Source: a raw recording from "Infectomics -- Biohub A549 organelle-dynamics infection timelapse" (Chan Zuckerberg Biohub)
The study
Live human lung adenocarcinoma A549 cells carrying a fluorescent organelle reporter and an infection sensor are imaged in 3D over time on Mantis, a label-free and light-sheet microscope. With this marker, two conditions were filmed: uninfected (6 fields, well C1) and Zika virus, MOI 5 (6 fields, well C2).

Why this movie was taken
It is one of the uninfected control fields (no virus or vehicle), for comparison with the infected well. Top: fluorescence; green = G3BP1 (cytosolic; gathers in stress granules), magenta = mCherry viral infection sensor. From general knowledge, not the record, such sensors are anchored in the endoplasmic reticulum and move into the nucleus once viral protease cuts them. Bottom: label-free phase of the same field, one plane. 66 frames, 10 min apart, 3 to 13.83 h after the other wells were infected (archive time taken as the first frame); 0.187 µm per pixel. Fluorescence is a projection that may not span the full cell depth, with gamma 0.7 and fixed contrast; the brightest parts can saturate. Bleaching, drift and focus are uncorrected. Fields of one well may overlap. The field was not chosen for any event.

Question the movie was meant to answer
Without virus, how do the cells, G3BP1 and the sensor look and behave over about 11 h?

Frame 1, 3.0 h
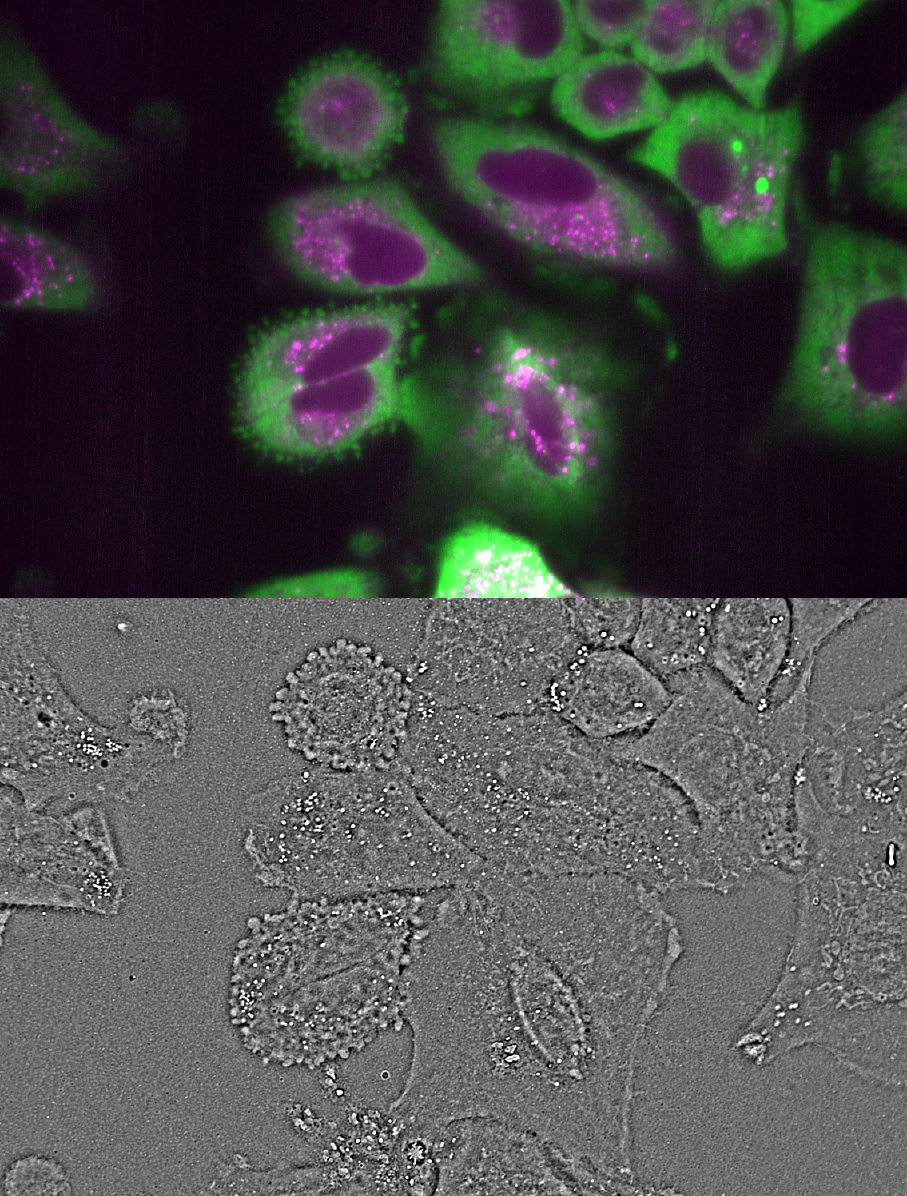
These are uninfected A549 lung epithelial cells, the baseline for judging what Zika does. G3BP1 is an RNA-binding protein that normally stays dispersed in the cytosol. When translation initiation stalls, as in many stresses, mRNA released from polysomes drives it to condense into stress granules [PMC10824102]. The sensor should stay tethered to the ER until viral protease frees its mCherry for the nucleus, so with no virus neither reporter should switch.

Most cells match that resting state: G3BP1 fills the cytoplasm smoothly and is largely excluded from nuclei. One cell in the upper cluster holds two round G3BP1 bodies, about 2 and 3 µm across. So few and so big, they could be overexpression aggregates rather than typical stress granules; whether they dissolve will help tell. Sensor signal gathers in perinuclear puncta, probably lysosomes, where mCherry keeps fluorescing [PMC3931630], while nuclei carry a dim, even signal. That nuclear level is the virus-free background, so faint nuclear mCherry alone cannot signify infection.

The population is uneven. Most cells are spread, one very thinly around a creased nucleus, and reporter levels differ widely. A rounded cell and a tight central pair are covered in G3BP1-containing blebs, showing strong cortical contractility. The pair lie like mirror images: a thin boundary runs between their flattened nuclei and each keeps its sensor puncta on the outer side, so they are probably two recently born sisters still respreading. The rounded cell may be the same, or stressed.

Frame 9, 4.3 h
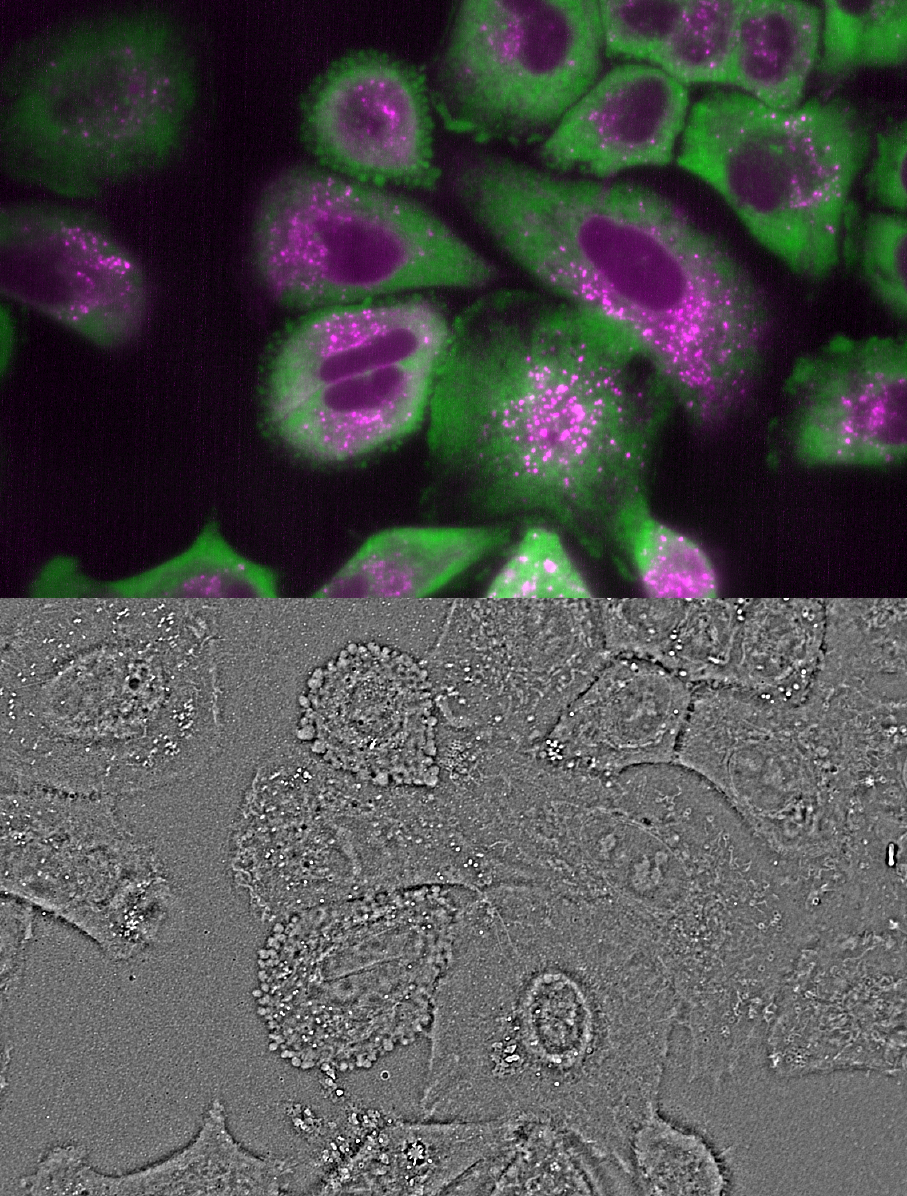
A spread cell at the right edge divides, so this uninfected culture is proliferating from the outset. Its nucleus is intact at 3.2 h; at 3.3 h it is round on radial retraction fibres with G3BP1 throughout, and by 3.5 h two daughters are spreading, with nuclei that exclude G3BP1. A rounded cell at the lower edge also parts into two bodies by 4.2 h, probably another division.

The cell with two large G3BP1 bodies disperses them. By 3.2 h one has shrunk to about 1 µm and the other has dimmed, and both are gone at 3.3 h; only a faint, irregular cluster of G3BP1 specks lingers beside the nucleus. Such fast loss argues against solid overexpression aggregates. A reversible condensate, perhaps raised by transient handling stress, fits better, though movement out of the imaged depth remains possible.

The large central cell pushes a broad lamella past its thin neighbour, and its nucleus follows by about 25 µm. Its sensor puncta stay ahead of the nucleus, as expected if these are lysosomes gathered near a forward-facing centrosome. The thin cell's nucleus changes from a creased spindle to a rounder oval, suggesting altered tension on it.

The rounded cell and the central pair remain blebbed after 80 minutes, so any respreading after division is slow. Nuclear sensor signal shows no clear rise.

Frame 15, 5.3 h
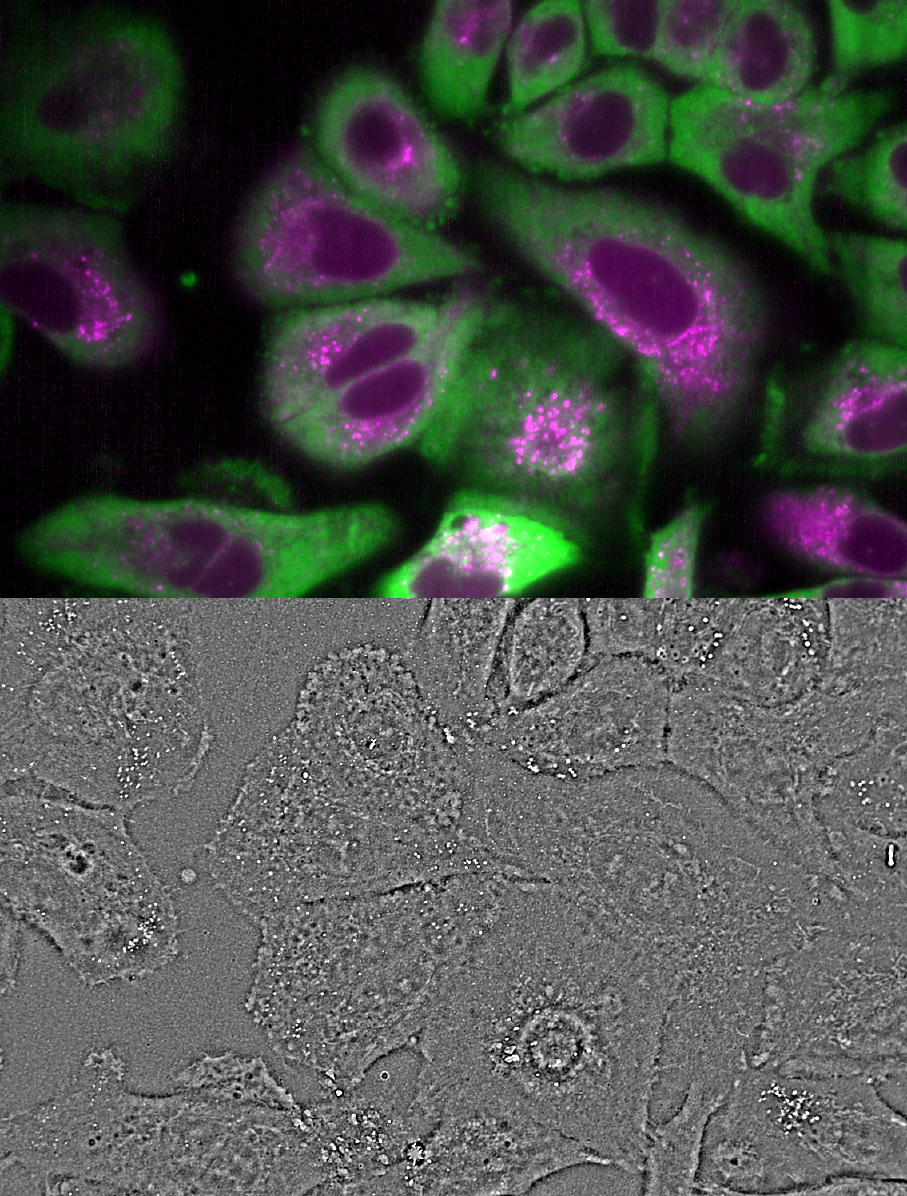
Divisions continue, but one of them comes undone. At the lower left, the two daughters that parted at 4.2 h are still separate cells at 4.5 h. Their nuclei approach at 4.7 h, and by 4.8 h one continuous cytoplasm holds two nuclei pressed together. The furrow probably regressed before abscission, leaving a binucleate cell, although daughters spreading over each other could look similar at first.

A cell in the upper cluster also divides. Its nuclear outline fades by 5.0 h; at 5.2 h two dark chromosome plates have moved apart within a rounded cell on retraction fibres, with G3BP1 filling the space between them; and two narrow cells occupy its place at 5.3 h. The strongly G3BP1-expressing cell at the lower edge probably divides too. At 4.3 h its cytosol dims and no nucleus is visible, at 4.5 h it is compact around a small dark body that excludes both reporters, and by 5.0 h it has respread around a smooth nucleus. Its other daughter would lie outside the field.

The blebbing cells calm their cortex and flatten. The central pair loses most of its blebs within about 10 minutes; the single cell quietens more slowly and still carries some at 5.3 h. Cortical tension probably fell as adhesions took hold, so blebbing here was not a step toward death. Elsewhere G3BP1 stays smooth, and sensor remains perinuclear without clear nuclear gain.

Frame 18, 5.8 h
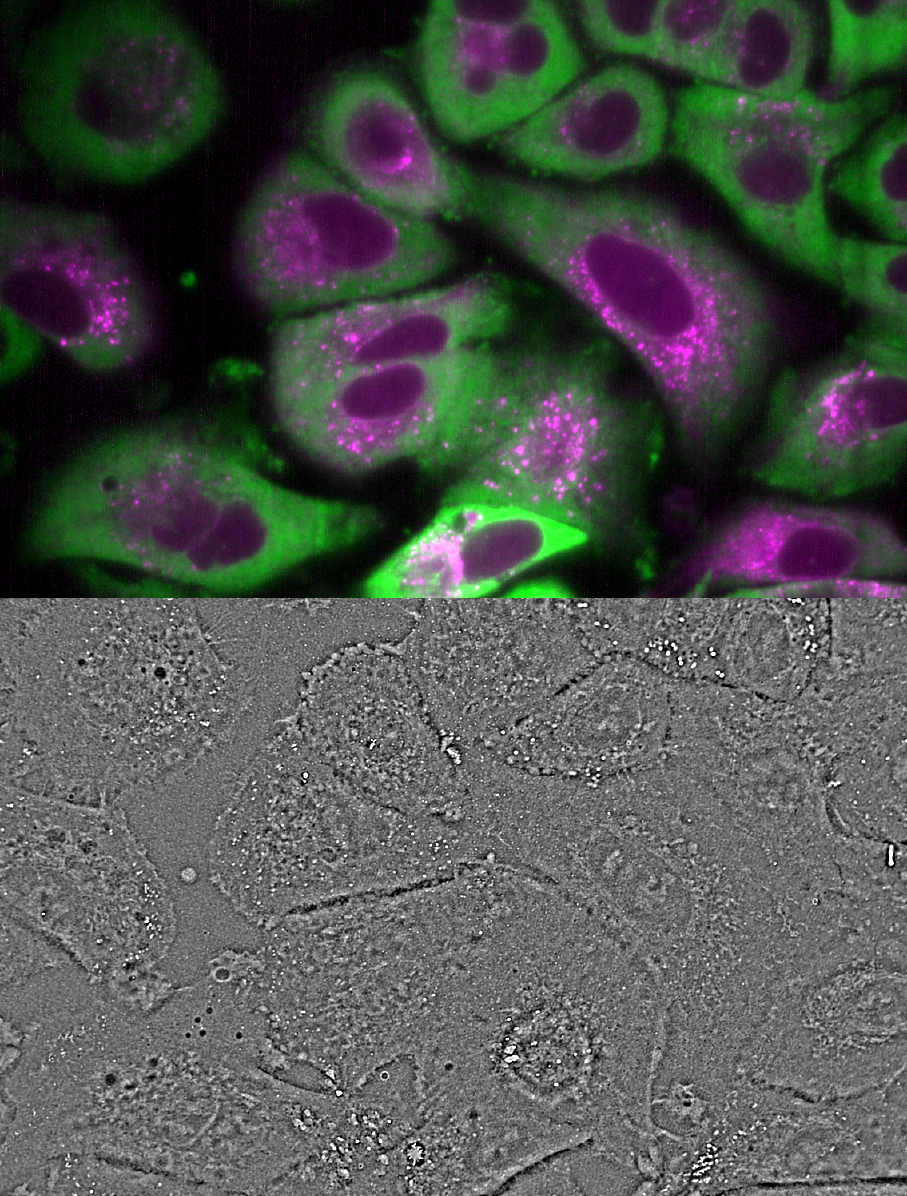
Cytokinesis now fails in the upper cluster. The gap between the two daughters closes from below by 5.5 h, and by 5.8 h one broad cell holds several nuclear lobes around a shared patch of sensor, with no boundary in G3BP1 or phase. Furrow regression, leaving a multinucleate cell, is the best explanation; tightly overlapping daughters remain possible. The lower-left cell formed by rejoined daughters looks alike: its two nuclei stay pressed together inside a single spindle-shaped cytoplasm, with most sensor puncta massed beside them. Two such cells in one uninfected field suggest that failed cytokinesis belongs to the baseline here.

Elsewhere cells keep crawling. The lower-left two-nucleus cell pushes a thin lamella roughly 15 µm into open substrate, nearly to its left neighbour, with G3BP1 visible in its ruffled tip. Actin assembly probably drives this, as free edges invite spreading. In the thin central cell, sensor puncta loosen from a compact cluster into a wider scatter, consistent with lysosomes moving outward along microtubules, although cell flattening could contribute.

Through this remodelling, G3BP1 forms no clear new granules and nuclear sensor stays dim, so motility alone does not trip either reporter.

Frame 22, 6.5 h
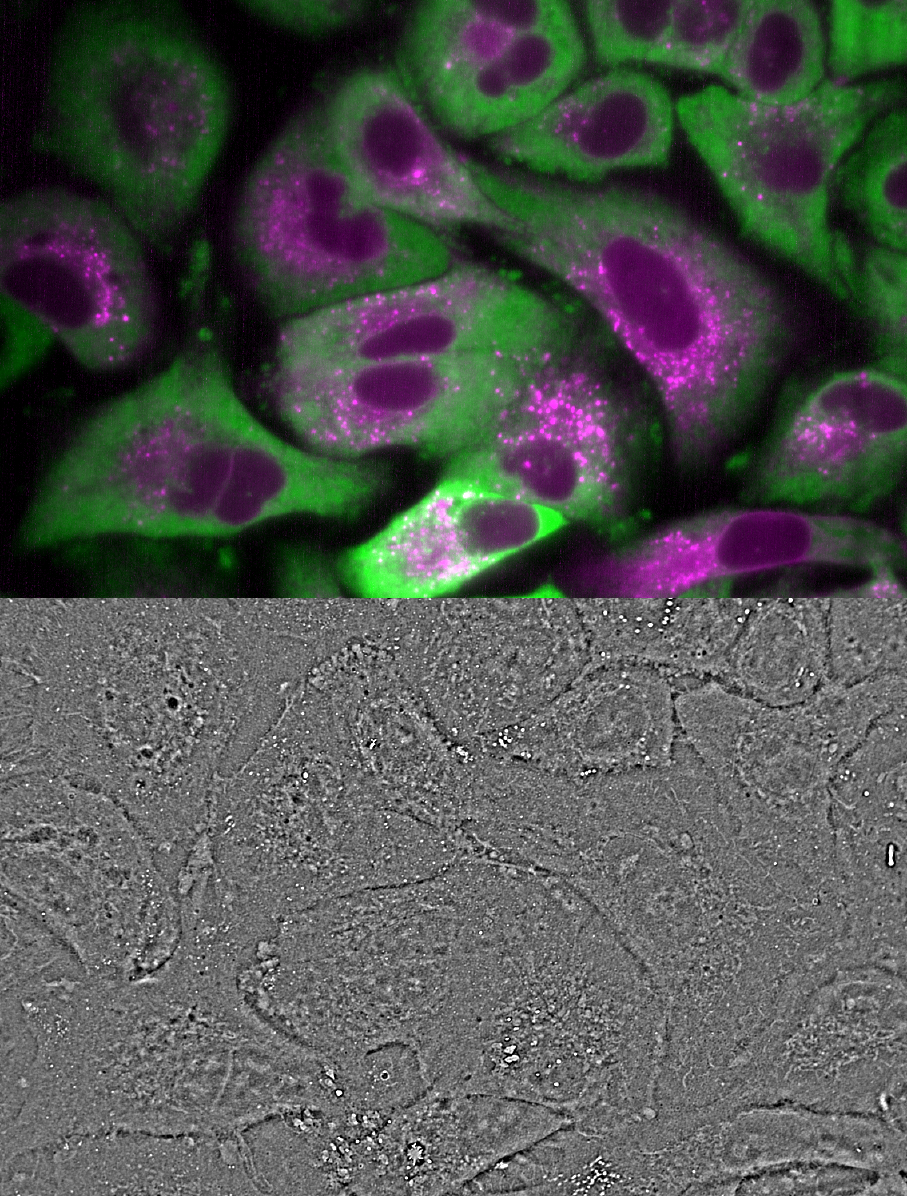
A nucleus is being deformed in the cell just above the central pair. It is a smooth oval until about 6.2 h, notches at 6.3 h, and by 6.5 h is deeply folded, with cytoplasm filling the cleft. The notch faces the crowding upper neighbour, away from the perinuclear sensor puncta, so pressure from that cell or local cytoskeletal force probably folds it. Nuclear sensor signal stays confined and dim, giving no sign of rupture.

In the thin central cell, nucleus and puncta separate: the nucleus emerges from beneath them at 6.3 h and lies to one side by 6.5 h, while phase-dense granules lose their tight ring. This suggests continued flattening and repositioning, although focus may contribute.

The lower-left two-nucleus cell extends a new process up into the narrowing cell-free gap. The multinucleate upper cell remains undivided, favouring furrow regression. G3BP1 stays smooth throughout, so nuclear deformation triggers no visible stress granules.

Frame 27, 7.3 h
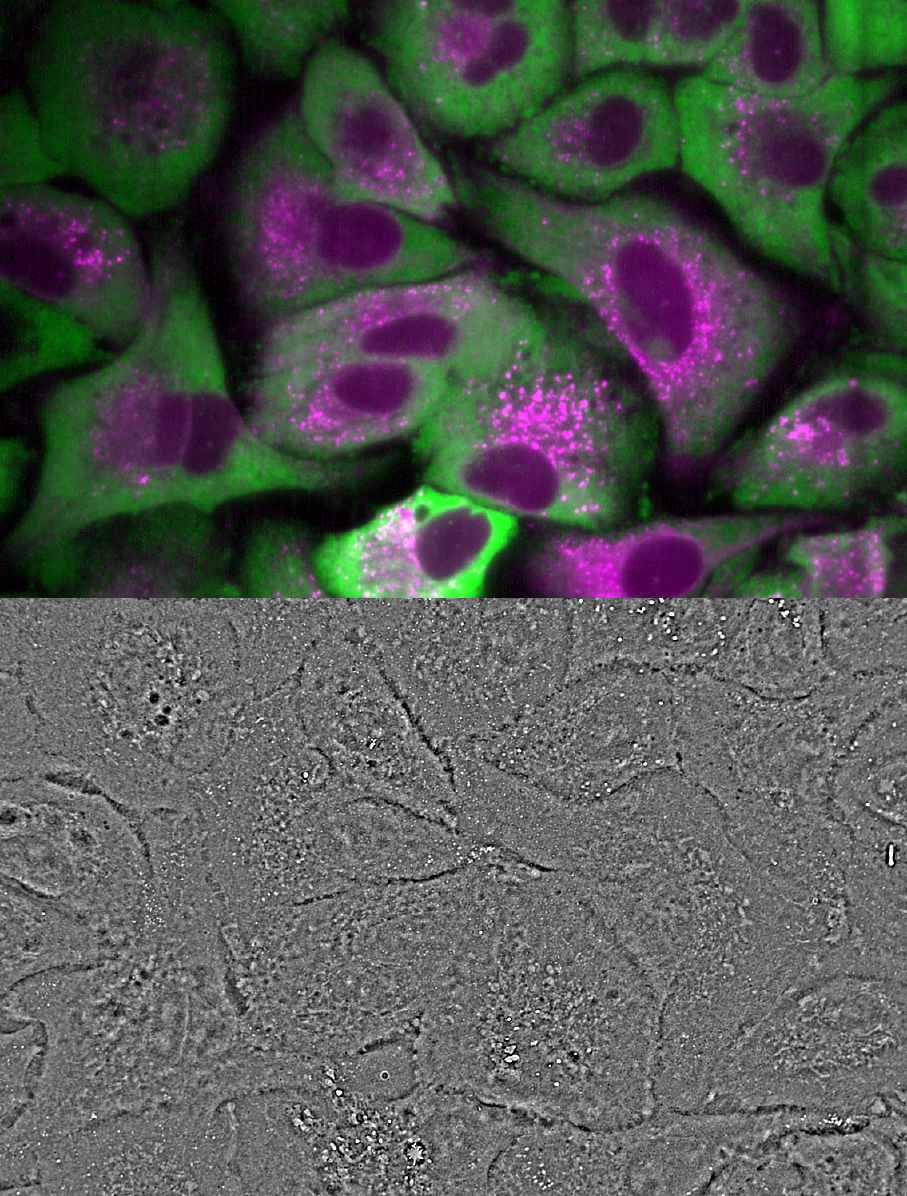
The folded nucleus recovers its shape. The cleft still divides it at 6.7–6.8 h, but by 7.0 h one compact body remains and by 7.2 h it is a smooth oval, shifted toward the cell's tapered end and away from the contact with the upper neighbour. This fits local mechanical loading, with an elastic lamina springing back once the nucleus moved clear, rather than lasting lobulation. The neighbour still presses in, so relocation probably relieved it. Nuclear sensor stays confined.

The thin central cell's small, creased nucleus also becomes a larger, smooth oval by 7.0 h, with sensor puncta massed on one side. Surrounding cytosolic G3BP1 looks stronger, probably because the cell body has thickened, which weakens my continued-flattening reading; focus may contribute.

The lower-left two-nucleus cell drives its upward process about 15 µm further along its left neighbour, filling open substrate. G3BP1 still forms no clear granules, so these shape changes remain stress-granule-free.

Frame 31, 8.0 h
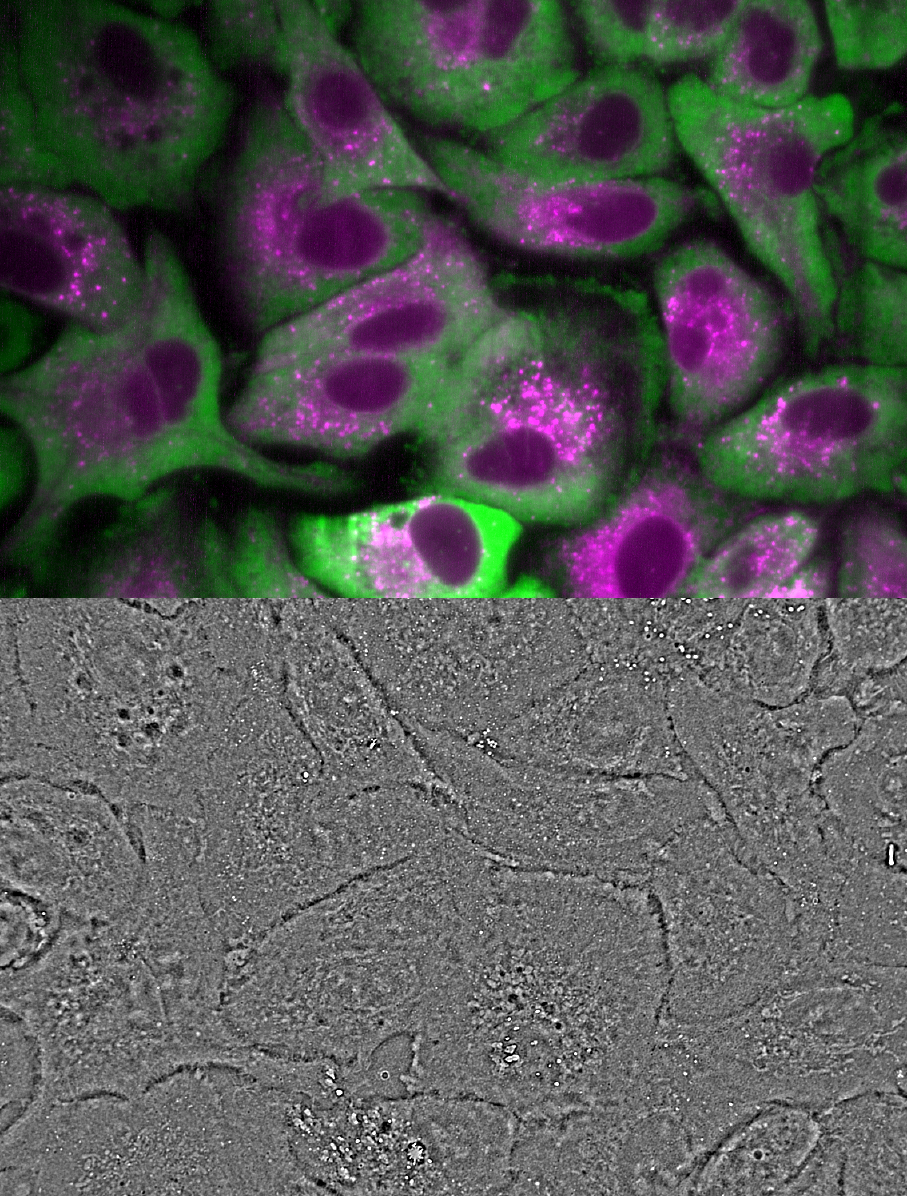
The large spread cell beside the thin central cell divides, and both daughters survive to respread. Its nucleus is intact at 7.3 h. By 7.5 h the envelope has broken down: cytosolic G3BP1 and sensor signal mix across the former nucleus, dark streaks there are probably condensed chromosomes, and the cell has pulled in to a crescent. At 7.7 h two small daughters sit on retraction fibres, and by 7.8 h both are spreading with rebuilt nuclei that exclude G3BP1. Envelope breakdown to separation takes 20 minutes at most. The residual fibres probably guide the rapid respreading.

Both daughters inherit sensor puncta, and no G3BP1 granules appear. Mitosis briefly overlays sensor on chromatin without protease, so that alone is not infection.

Unlike the upper and lower-left cells, these daughters stay apart, so cytokinesis here succeeds. The lower daughter, clearly separate, has a lobed nucleus around its puncta, so nuclear lobes alone are weak evidence for furrow regression; in the upper cell the closing gap and shared cytoplasm carry more weight.

